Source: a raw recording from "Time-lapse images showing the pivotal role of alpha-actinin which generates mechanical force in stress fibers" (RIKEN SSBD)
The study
The authors reduce the actin crosslinker alpha-actinin in mouse C2C12 myoblasts with an shRNA against all four isoforms (knockdown, not knockout) and compare with a non-targeting shRNA. The collection holds confocal movies of stress fibers, FRAP of GFP-actin, and 4-hour phase-contrast movies of sparse cells on fibronectin-coated glass or 2.3 kPa polyacrylamide gel.

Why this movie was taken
It is one of several single-cell migration recordings, here knockdown cells on fibronectin-coated glass, seeded sparsely and grown overnight. Grey is phase contrast (Nikon BioStation IM, 37 °C, 5% CO2); there is no fluorescent marker, so alpha-actinin and stress fibers are not labelled. 25 frames, 10 min apart, 0 to 240 min; 0.441 µm per pixel, field 353 x 265 µm. No stimulus or drug is recorded. Each frame is one of 7 focal planes 2 µm apart, chosen for sharpness; the plane changes at frame 14 (130 min), so a step in focus or halo there comes from processing. Contrast is fixed, bright halos can clip, and drift is not corrected. Stationary blurred rings or shading, and whole-field brightness changes, are probably instrumental (inferred).

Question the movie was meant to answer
How do sparse alpha-actinin knockdown myoblasts on glass behave over 4 hours, in position and in shape?

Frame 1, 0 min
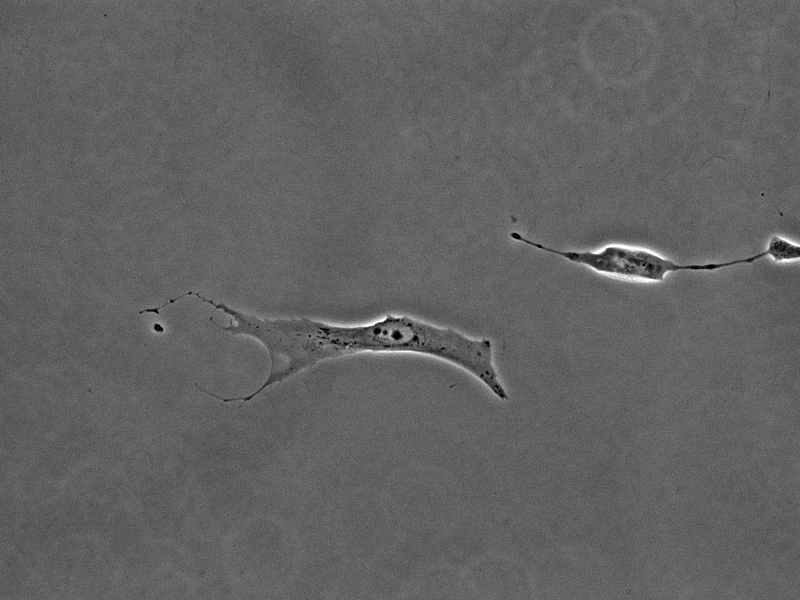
These are C2C12 myoblasts, mononucleate muscle precursors that crawl by pushing out actin-rich protrusions, gripping fibronectin through integrins, and pulling the rear free with myosin II. Alpha-actinin normally crosslinks actin filaments along stress fibers and helps couple them to adhesions, so its knockdown could alter how traction is built, held and released. The movie asks whether these cells still move and reshape on rigid glass; without control cells here, no feature can be pinned on the knockdown.

After a night on the substrate, the cells are adherent and elongated, but in different states. The larger cell is thin and well spread, with its nucleus and dark nucleoli clearly visible. Its smooth concave edges run between anchored corners, as expected when cortical tension pulls the membrane inward between adhesions. At its forked end, long beaded threads bordering a deep bay look like retraction fibers, so that end has probably withdrawn recently, though one frame cannot give direction.

The second cell has a thicker body, shown by its strong phase halo, and two slender processes. One ends in a small knob that may be an adhesive tip; the other reaches a cell at the field edge, and whether they touch, or remain joined after division, is unresolved.

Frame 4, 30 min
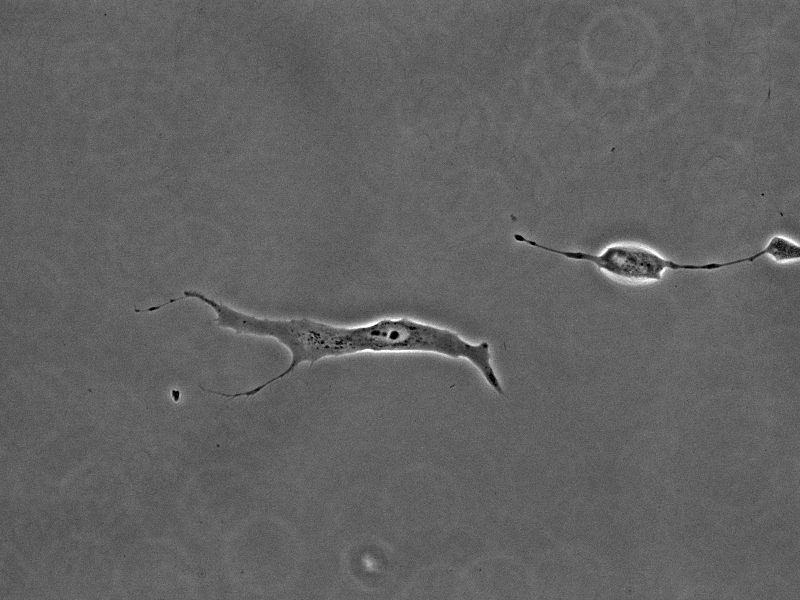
The larger myoblast is drawing in its sheets while its ends stay anchored, so it reshapes without yet travelling. The bay at its forked end holds until 10 min, then deepens by roughly 9 µm by 20 min and changes little afterwards. That supports the earlier reading of withdrawal there, and the jump suggests local adhesions let go under myosin tension, though neither was imaged. The two branches remain attached, and the upper one thickens where it was a beaded thread, so cytoplasm has probably flowed back into it. The opposite end also narrows, mostly by 20 min, into a tapered tail whose tip barely shifts. With both ends contracting and the nucleus nearly still, the cell shows no clear front.

The second cell gathers its shoulders into a compact body between its two persisting processes. Its stronger halo, without a recorded focal-plane switch, indicates thickening. Contraction with reduced spreading is probable; early mitotic rounding is possible, but no chromosomes are resolved.

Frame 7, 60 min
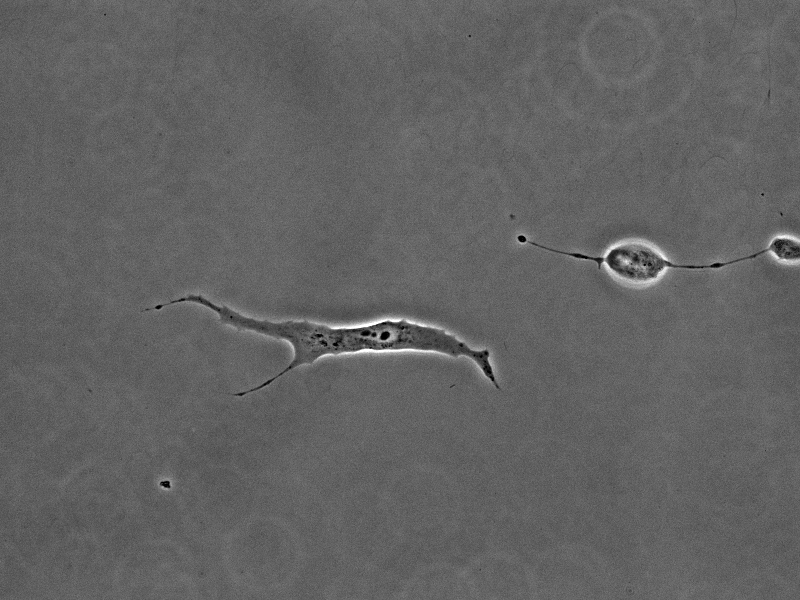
The second myoblast keeps rounding up, pulling its cytoplasm into a nearly smooth oval body while both processes stay in place. Its shoulders smooth out, although a blunt corner next to the process joining the edge cell is still there at 60 min, and the halo almost closes around it. The cortex is probably contracting as the body loses its spread attachments. The free process pinches to a thin neck with a small spur by 50 min, and its elongated tip becomes a compact bead that barely moves. That tip has probably lost most of its spread contact yet still holds. The edge cell also becomes less angular. Paired mitotic entry, as sisters sometimes show, is possible, but no chromosomes are resolved, and shared contraction or loss of adhesion remains an alternative.

The larger myoblast withdraws the lower branch's faint distal thread by about 14 µm, mostly after 50 min, and the branch straightens as if under tension. The upper arm slims and the tail tip retracts about 2–3 µm. Its nucleus creeps 3–4 µm toward the fork, but with both ends shortening, this is not yet clear migration.

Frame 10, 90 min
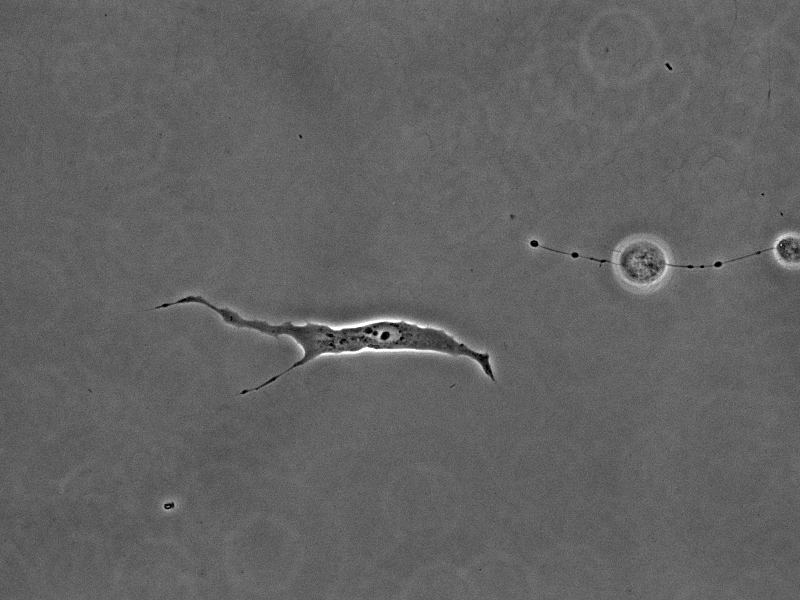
The second myoblast completes its rounding, more probably by letting go of the substrate than by entering mitosis. Its oval body, about 27 by 16 µm, holds its outline until 70 min and then draws up into a near-sphere about 20 µm across, mostly by 90 min. The dark spots within it give way to an even granular texture, which could mean nuclear disassembly or simply a thicker cell. Two things count against mitosis: the rounding has taken about an hour without a metaphase plate, and the far adhesive tip slips about 5 µm toward the body, mostly after 70 min. In other cells, retraction-fiber tips stayed put in mitotic rounding but slipped when interphase cells rounded during detachment [PMC10165398]. Mitosis is not excluded, since no chromosomes are resolved. As cytoplasm drains inward, both processes thin and break up into beads, a pearling expected when membrane tension acts on a poorly supported tube, but they stay continuous as tethers. The edge cell rounds too, so a cause shared by the pair is likely.

The larger myoblast keeps shrinking slowly: its fork deepens by about 4 µm and its three tips pull in by about 3–5 µm, the tail most. Its nucleus stays put, so the earlier creep has not become migration.

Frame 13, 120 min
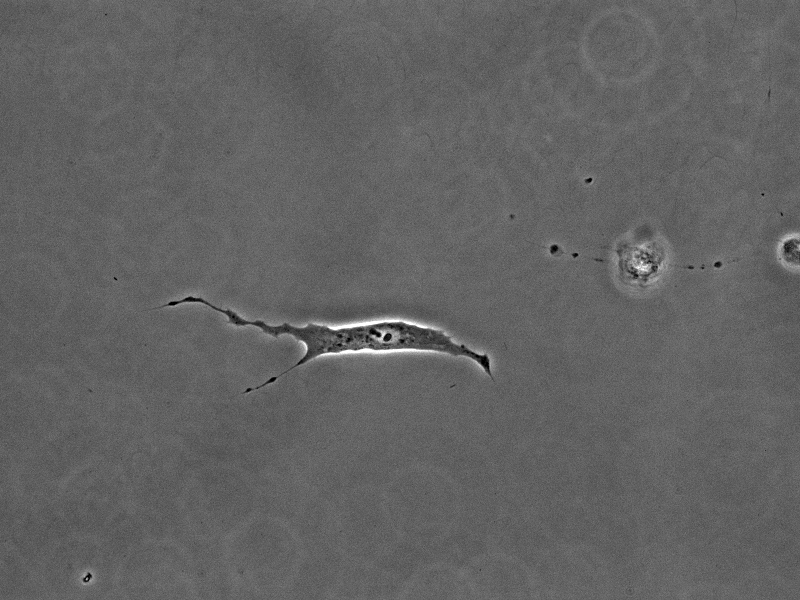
The second myoblast is losing its integrity, so dying now looks much likelier than dividing. It stays round until 100 min, then widens by about 2–3 µm as its granules coarsen around a bright core by 110 min. By 120 min its outline is ragged, its halo has weakened and a pale bleb about 9 µm wide bulges from one side. The pale bleb probably holds dilute cytoplasm where membrane has come off the cortex. No metaphase plate or furrow appears, though mitotic cells can bleb too and there is no death marker.

Its tethers fail first: the link to the edge cell is lost from view by 100 min and the opposite one looks broken by 110 min, stranding beads that stay put, probably still stuck to fibronectin. The far tip slides about 8 µm inward by 100 min, then stops, leaving a faint trailing thread. The edge cell remains round.

The larger myoblast barely changes; its forked tips and its tail tip each creep in by about 2–3 µm without net travel.

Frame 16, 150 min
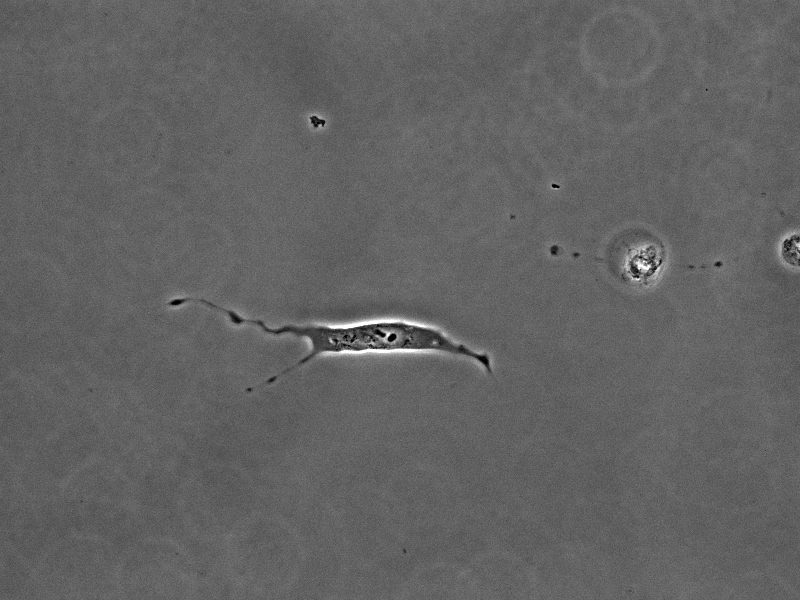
The second myoblast is now very probably dying by swelling, as its membrane lifts off a shrunken interior. The one-sided bleb becomes a pale, smooth envelope around much of the body by 130 min, then rounds into a balloon about 27 µm across, while the coarse, bright granular core, about 16 µm wide, sits off-centre inside. The switch in focus at 130 min may sharpen this, but the rounding continues afterwards in the same plane. Water has probably entered as ion control and cortical attachment failed. In other cell lines, gradual rounding and loss of contact before blebbing went with apoptosis, while persistent large blebs and swelling marked lytic death [PMC6994697]; this cell shows both, so lysis late in apoptosis and primary necrosis remain alternatives. Its stranded beads stay in place, consistent with adhesion.

The edge cell's contents look clumped into dark and bright patches, but this appears at 130 min together with the focus switch, so it is weak evidence that this cell follows the same course.

The larger myoblast keeps thinning its upper arm into a beaded strand, and its fork deepens about 3 µm. Small phase-bright vesicles, probably vacuoles, appear near both ends of its body by 150 min. Its nucleus shifts only about 2 µm toward the tail, so it still has not travelled.

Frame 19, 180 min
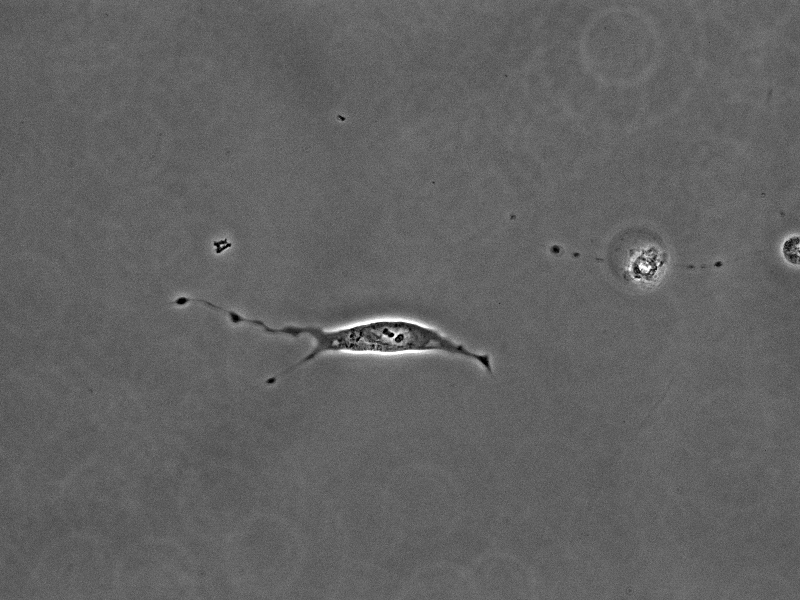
The larger myoblast is pulling its contents toward the tail. The fork now behaves like a rear, but the opposite end puts out no leading edge, so this is asymmetric retraction rather than crawling. The lower branch loses about 10 µm, over half of it after 170 min, as its end bead slides into a second bead that stays put. That second bead has probably become the anchor once the distal attachment gave way. The body's fork-side shoulder draws in several micrometres, while the fork base itself moves only about 2 µm, the upper tip about 2–3 µm, and the tail tip holds. The nucleus moves about 3–4 µm tailward, mostly after 160 min, continuing its earlier drift. The body tapers around it into a spindle, consistent with myosin tension working against the surviving tail anchor. The small vacuoles near both ends persist.

The ballooned myoblast barely changes, with no recovery or further marked swelling, supporting death. Its stranded beads remain in place. The edge cell stays round and clumped, shrinking slightly in an unchanged focal plane, still without division.

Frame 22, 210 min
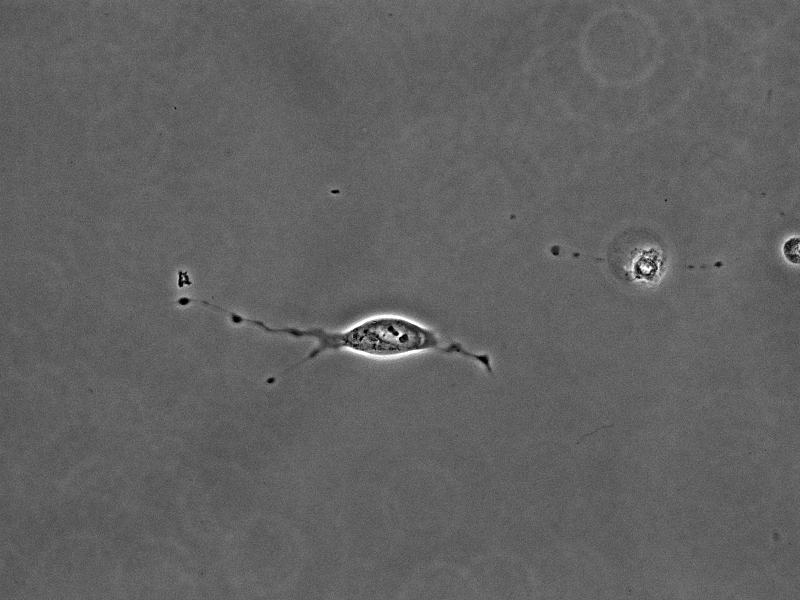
The larger myoblast is now pulling itself into a compact body, repeating the early shape changes of the cell that later ballooned. Its spindle shortens by roughly 10 µm and thickens from about 13 to 16 µm, with a stronger halo and no recorded focal-plane switch. Both shoulders draw in, while the lower bead and tail tip hold and the upper tip slips only about 1 µm. Cortical contraction with loss of spread contact under the body is probable. Late in the interval, mostly after 200 min, the tail neck thins and a bulge forms along it, resembling the pearling seen earlier in the other cell's processes.

The nucleus moves only 2–3 µm further tailward, and contraction from both sides makes my earlier front–rear reading less convincing. Its nucleoli remain distinct, so nuclear disassembly is not evident; early mitotic rounding, reversible contraction and early dying all remain possible.

The ballooned cell's envelope holds while its core perhaps compacts slightly, and the edge cell remains round and undivided.

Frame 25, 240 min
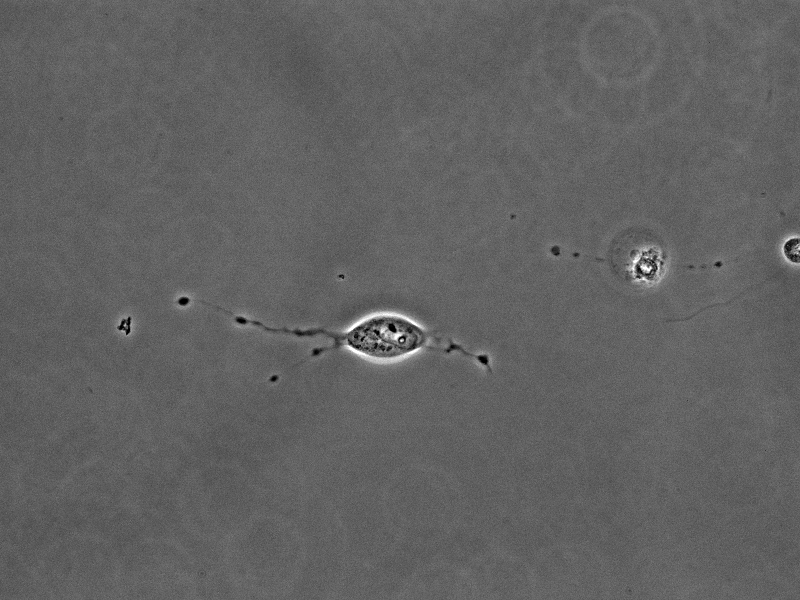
The larger myoblast keeps gathering its contents into a compact body, shortening by about 6 µm and thickening by 2–3 µm in an unchanged focal plane, so cortical contraction still exceeds spreading. The tail-side shoulder draws in, and the pale bulge on the thinned neck persists, either a bleb or fluid-filled pearl. At the other pole the web between the two branches pulls back by about 6 µm, mostly after 230 min. The upper tip and tail tip hold, but the lower bead slips about 2 µm inward, a bead midway along the upper arm about 2–3 µm, and the lower branch's root condenses into another bead. Pearling is therefore spreading as the processes empty.

The nucleus hardly moves and still shows an outline and nucleoli, which argues against mitotic entry having passed nuclear breakdown. The larger nucleolus turns into a dark ring whose centre brightens step by step from 220 to 240 min. This may be a cavity within the nucleolus or a vacuole lying over it, though the optics of a thickening cell could add to it. Early dying is plausible, but the cell has neither ballooned nor become ragged.

The ballooned cell and the edge cell barely change. Over four hours these cells have retracted, rounded or probably died without net migration; without matched controls in this field, the knockdown's part is unknown.

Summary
Myoblasts stay spread by balancing actomyosin contraction against integrin adhesions to fibronectin, and crawl when new protrusion outpaces rear release. Here contraction or loss of adhesion dominated, and no cell built a lasting leading edge. The larger cell began spread and forked (0 min). Its bay deepened by 20 min, its branches and tail then thinned between persisting anchors, and after 180 min its body gathered into a lens about 35 by 17 µm, with pearled processes (240 min). Its nucleus and nucleoli remained visible.

The second cell rounded slowly by 90 min while its far adhesive tip slipped, which fits detachment better than mitosis. Its tethers then fragmented by 100–110 min, a bleb appeared by 120 min, and by 150 min a pale envelope ballooned around a compact granular core. No division followed, so death by swelling is the best reading, although no death marker was used. The edge cell rounded too and later shrank slightly; it looked clumped from 130 min, when the focal plane also changed, so its fate is unresolved.

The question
This movie answers the question partly. In position, the cells stayed almost where they started: the larger cell's nucleus moved about 5 µm toward the fork by 90 min, then about 8 µm back by 210 min, a net 2–4 µm, while its ends drew inward. In shape, they changed strongly, from elongated to retracted or rounded (0 against 240 min), and one probably died (120 and 150 min onward). These behaviours are clear, but only two cells are fully in view, and a probably dying cell is poor evidence about migration.

Other recordings of the same set suggest that this field is not typical of the knockdown. One knockdown cell stayed spread and carried its nucleus roughly 60 µm in 4 hours, about as far as a non-targeting cell (roughly 50 µm), and another divided and its daughters spread again. A further knockdown cell did round and turn granular late, as the second cell did here. With so few cells and no readout of alpha-actinin, adhesions or force, neither the immobility nor the death can be assigned to the knockdown.

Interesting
1. The processes pearl as the bodies round, and the second cell's broken tethers leave beads in place to 240 min. Tension acting on tubes with weakened cytoskeletal support may drive this, with residual adhesions holding the beads. The pearling is clear; its cause is a guess. Image actin, microtubules, paxillin and a membrane dye, with and without blebbistatin.

2. The second cell swells around a shrunken core. Rounding and detachment before blebbing fit apoptosis, while a persistent large bleb and swelling fit lytic death [PMC6994697], so primary necrosis and late apoptosis are not separated. Combine propidium iodide, annexin V and a caspase reporter, then test caspase inhibition.

3. The second and edge cells round almost together, and the larger cell follows about two hours later, its larger nucleolus becoming a bright-centred ring (220–240 min). A shared stress, such as light or shRNA toxicity, is possible, as is a common history for the first pair. Confidence is low with three cells. Track lineages, score rounding and death across all non-targeting, knockdown and rescue recordings, and vary light exposure.

